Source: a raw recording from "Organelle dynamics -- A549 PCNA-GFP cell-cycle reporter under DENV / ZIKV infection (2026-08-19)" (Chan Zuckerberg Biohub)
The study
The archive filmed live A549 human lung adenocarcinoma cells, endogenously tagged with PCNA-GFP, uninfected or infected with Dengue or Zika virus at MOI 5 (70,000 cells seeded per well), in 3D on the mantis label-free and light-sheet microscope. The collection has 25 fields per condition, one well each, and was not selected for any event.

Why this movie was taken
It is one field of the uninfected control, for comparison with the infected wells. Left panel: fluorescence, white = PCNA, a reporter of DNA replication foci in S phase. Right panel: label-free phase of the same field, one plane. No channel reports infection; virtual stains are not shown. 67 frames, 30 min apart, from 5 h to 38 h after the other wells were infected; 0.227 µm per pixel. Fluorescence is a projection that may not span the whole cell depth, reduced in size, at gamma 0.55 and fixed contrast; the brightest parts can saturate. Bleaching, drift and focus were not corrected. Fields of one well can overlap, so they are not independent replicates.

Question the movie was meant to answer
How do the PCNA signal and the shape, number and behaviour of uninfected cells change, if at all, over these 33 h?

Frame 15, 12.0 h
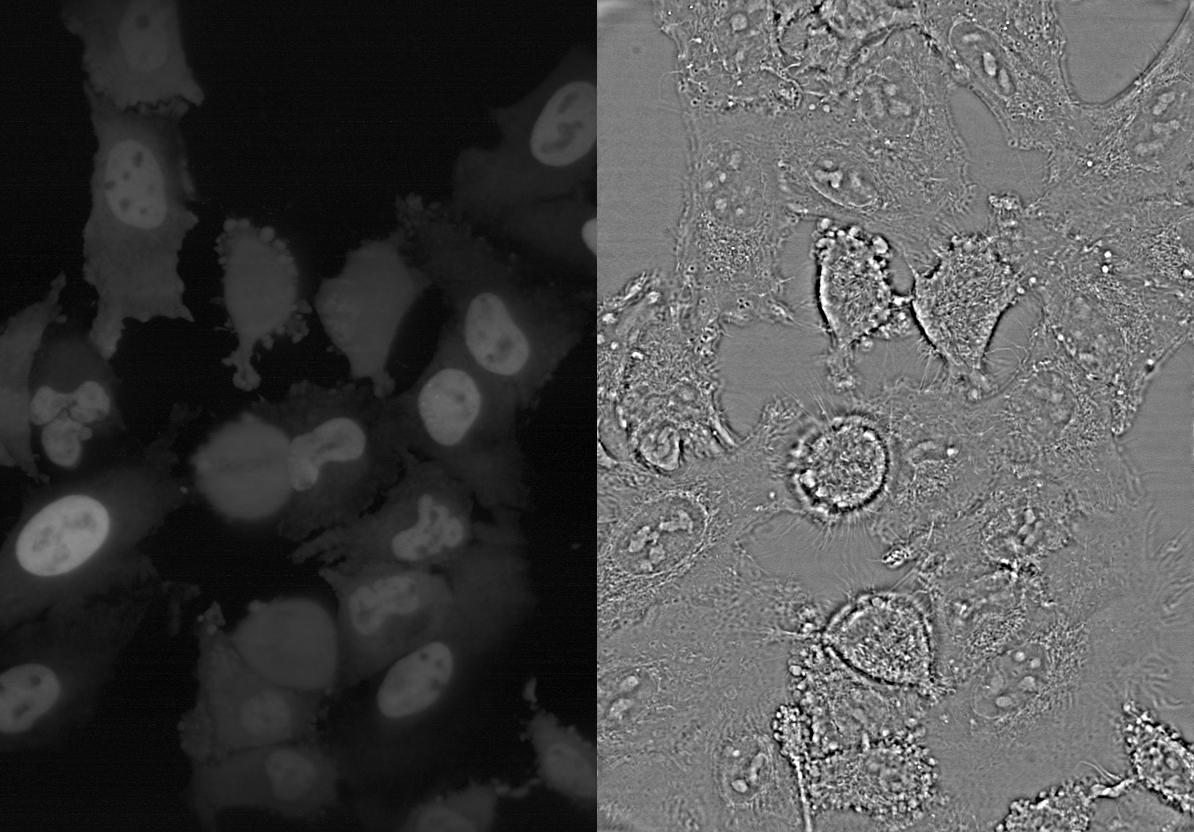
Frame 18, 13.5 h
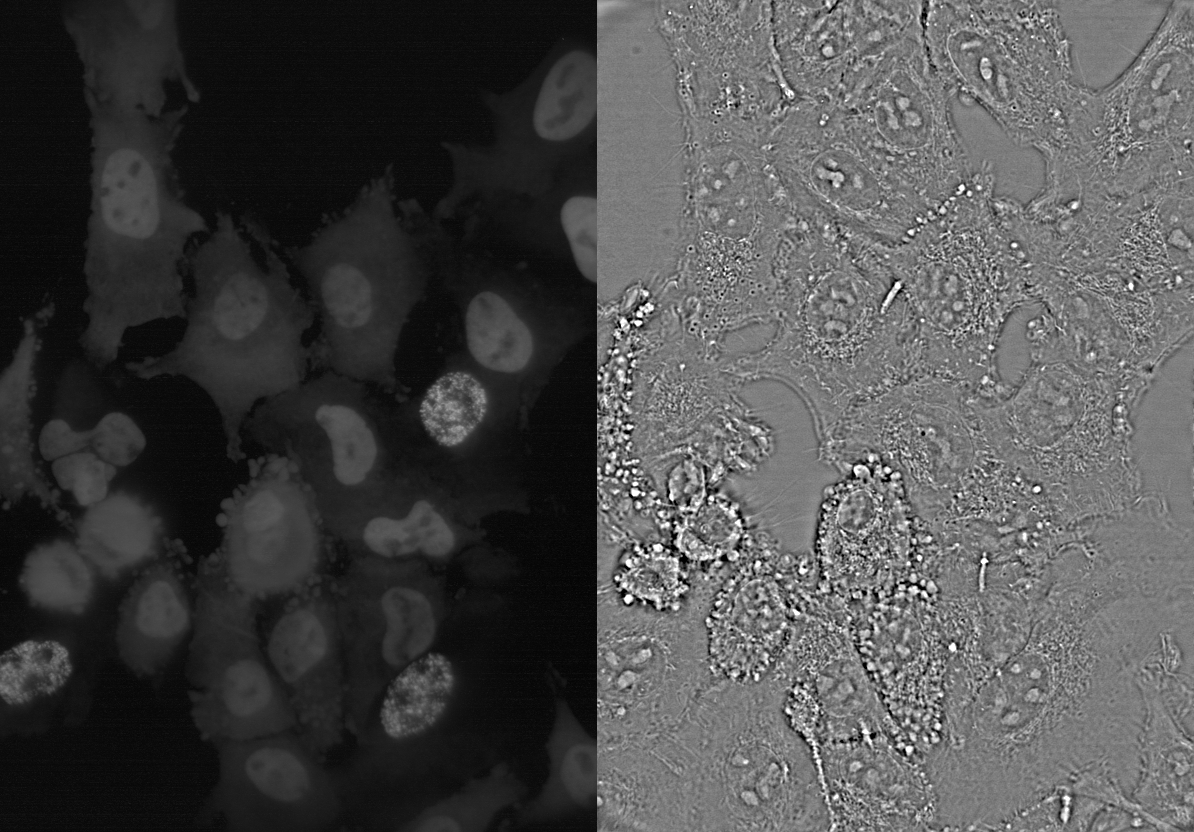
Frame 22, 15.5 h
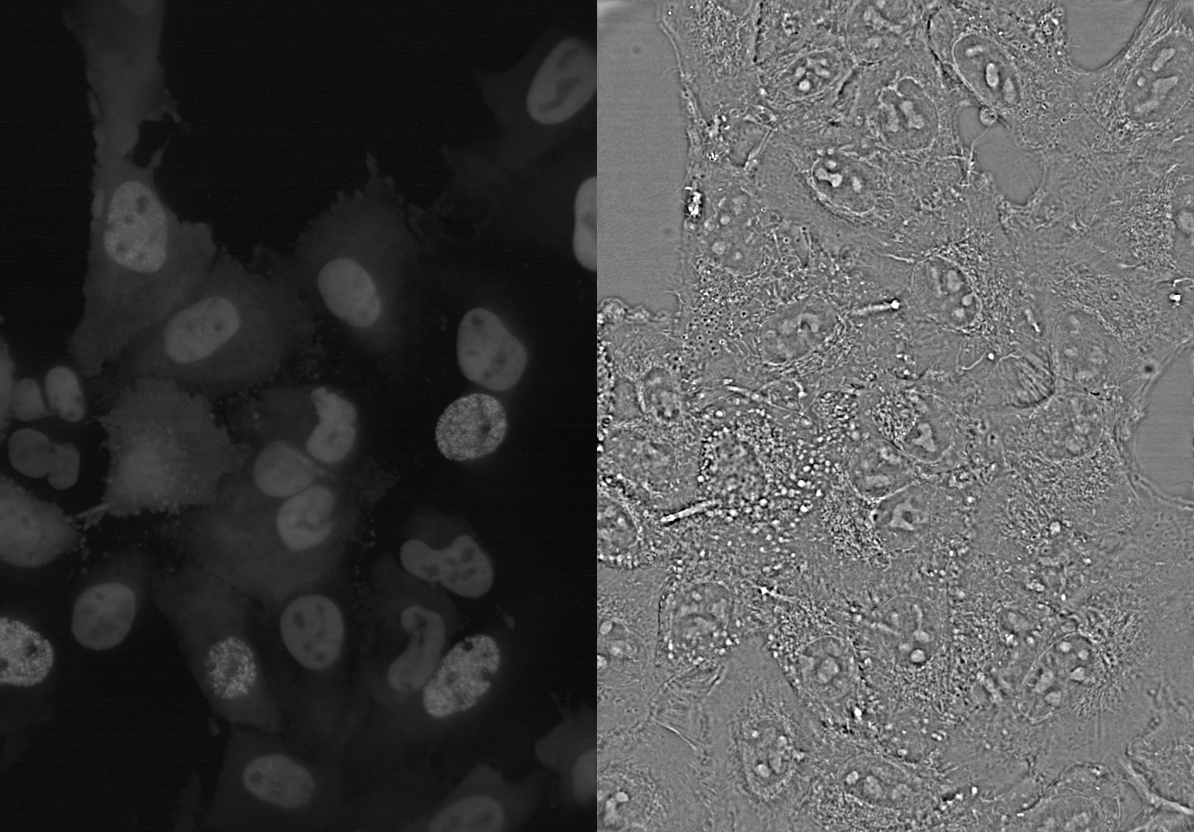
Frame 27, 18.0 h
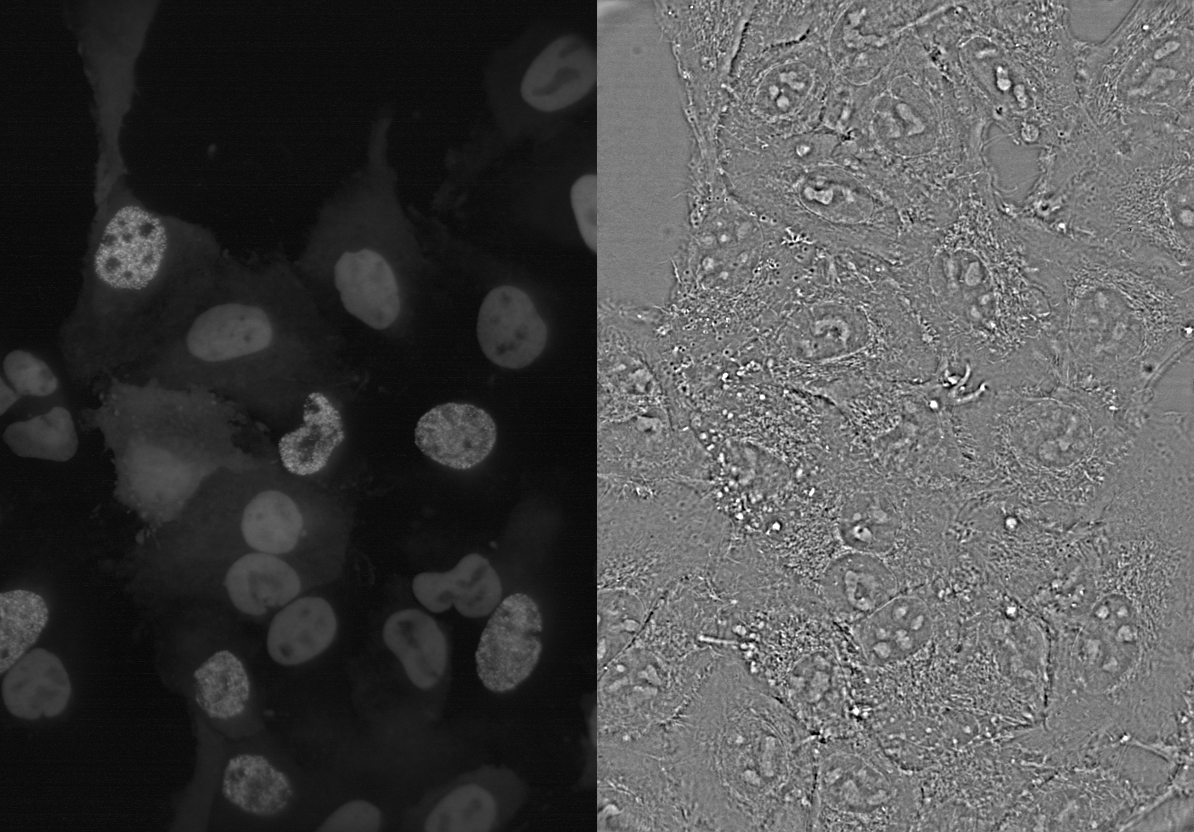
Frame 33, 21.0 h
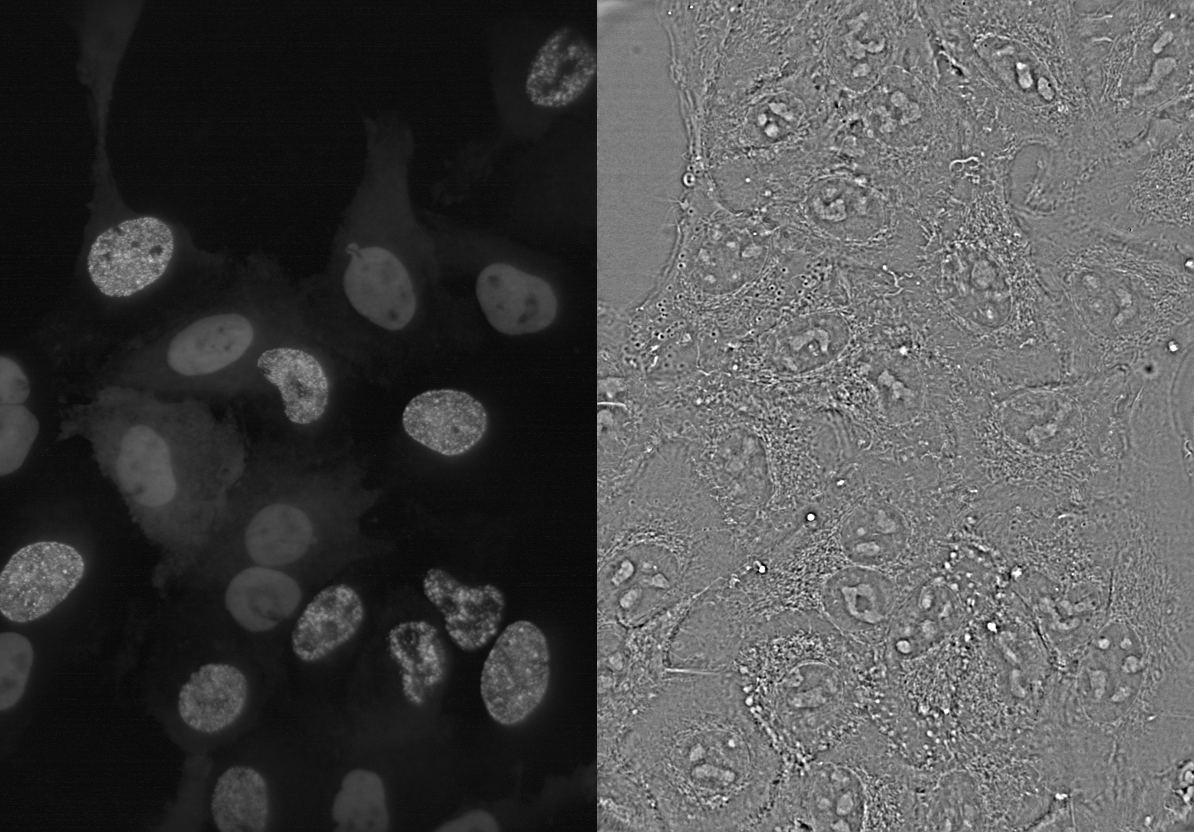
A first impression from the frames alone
A probable binucleate cell stays unreplicated while its two nuclei dim unequally. The mitotic cell becomes a rosette of blebs at 12.5 h without an obvious furrow, then holds two nuclei. Neither gains foci for at least 15 h. From about 21 to 29 h both nuclei look dimmer, one nearly vanishing at 24.5-26.5 h while the other remains visible, although neighbouring replicating nuclei stay bright. Unequal PCNA in one cytoplasm would need different import or retention, or different depth. Tetraploid cells with working p53 often arrest in G1; falling PCNA would fit exit from the cycle, but this is inference.

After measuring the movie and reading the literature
Probable two-nucleus cell; one nucleus dims, cause open
One uninfected lung cancer cell probably failed to split after mitosis and kept two touching nuclei without visible replication foci for about 16 hours; one nucleus then became much dimmer than the other, but a flattened image cannot show whether it lost the protein or moved in depth.

What cannot be tested comes first. There is no membrane channel to prove two nuclei in one cell, no z-stack to measure PCNA amount, and no later fate, because the pair leaves the field. This is one cell; nothing like it was noticed in three other uninfected fields of the well, viewed at sampled frames.

Seen: an uninfected A549 cell is in metaphase at 12.0 h, a rosette of blebs without a furrow at 12.5 h, and one rounded body with two touching nuclei at 13.0 h. The nuclei travel together. When they part slightly at 24.5-26 h no border is visible between them, and from 28 h one outline with an even cytoplasmic signal surrounds both. The one cleaved pair examined closely in another field shows a furrow and a beaded border. I infer failed cytokinesis, about 75%. A Y-shaped phase line between the nuclei at 15-17 h speaks against it.

Neither nucleus shows foci by eye for about 16 h. A reference nucleus also waited many hours and then gained foci, so arrest is not shown.

After undoing the display gamma, nucleus A rises above its sister (A/B 1.66 at 18-19 h), falls from 142 to 20 by 24.5 h, and recovers to about 30. B drifts from 113 to 46. Over 21.5-29 h A fell to 0.34, B to 0.56, and two references to 0.62 and 0.79. A stands out; B barely does.

The projection could have produced the difference: the caption says it may not span the cell depth. A's brightness follows its nucleolar contrast in the phase plane (0.83), and its jump at 16.0-16.5 h coincides with sharpening there while B is unchanged. But both series drift, changes correlate only 0.38, and other nuclei reach 0.6-0.78. In the steepest drop, 24.0-24.5 h, A halved while phase contrast did not fall (49 to 53) and its edge narrowed. Steps along image rows exceed the 95th percentile in 2 of 31 A frames but also 1 of 31 B frames, so they decide nothing. I put depth or projection as a major cause at about 50% and a true difference at 30-35%.

PCNA loss on leaving the cycle is published (PMC5464964), and G1 arrest of binucleate cells is disputed (PMC554097). What would be new is unequal PCNA between two nuclei of one cell, at 0.18. The archive's z-stack and membrane prediction could test it.

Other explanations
1. Two separate daughters pressed together, about 25%. For: the Y-shaped line; cytoplasm near A about twice that near B at 18-22 h; freshly divided nuclei also lie side by side late in this movie. Against: no border in frames 40-43, even cytoplasm at 28-29.5 h. Unequal PCNA between two cells would be ordinary.
2. True unequal PCNA retention or loss in A, about 30-35%. For: A fell more than 2 of 2 references and B; its outline and nucleoli stay sharp through the steepest fall. Against: abrupt two-way changes, partial recovery, reversal of the ratio. In one cytoplasm it also requires rival 1 to be wrong.
3. Bleaching alone, under 5%: it cannot reverse A/B. It may contribute to B's fall, as C and D also fall.
4. Cell-cycle exit, about 35% as a contributor, untested. For: no visible foci for about 16 h; PCNA loss is a published quiescence marker. Against: B falls about as D does; C waited many hours and then gained foci.
5. A neighbour's overlapping cytoplasm: too weak (about 10-30 units) for a loss of about 120, but it disturbs the cytoplasm readings until about 24 h.

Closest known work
Nearest opened: PMC5464964, endogenous mRuby-PCNA falling gradually over 48 h of serum starvation as a marker of cell-cycle exit; not seen on contact inhibition in HeLa. Same: tagged PCNA falling without S phase. Differs: no comparison of two nuclei in one cell.
PMC554097 (opened at passages): binucleate fibroblasts after blocked cytokinesis; tetraploidy itself does not impose G1 arrest, and treatment damage is the likely cause. Same: binucleate cells and S entry. Differs: drug-induced, fixed BrdU assay. It weakens the arrest argument.
PMC8703172 (opened, no match for 'sister' or 'PCNA').
Abstracts only: PMC4224386, PMC5287111, PMC8986533, PMC11755469 (neighbours mistaken for a binucleate cell, which is rival 1).
Left as new: only the changing A/B ratio in one cell, and only if it survives a z-stack. None of the searches returned that comparison, but they were few.

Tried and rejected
The first automatic tracker returned nothing and was rewritten. The rewritten tracker followed A and B only in pieces, so their values rest on hand-placed centres, checked by overlay. Cytoplasm rings are unreliable until about 24 h. Edge width did not support defocus. The row-step test, which I first counted for a depth effect, is near chance (2 of 31 A frames, 1 of 31 B frames) and is withdrawn as evidence; depth was lowered from 65% to 50%. A swapped third nucleus was rejected on continuous position and nucleoli. Sister-pair brightness ratios were not measured systematically; one other pair was viewed only.

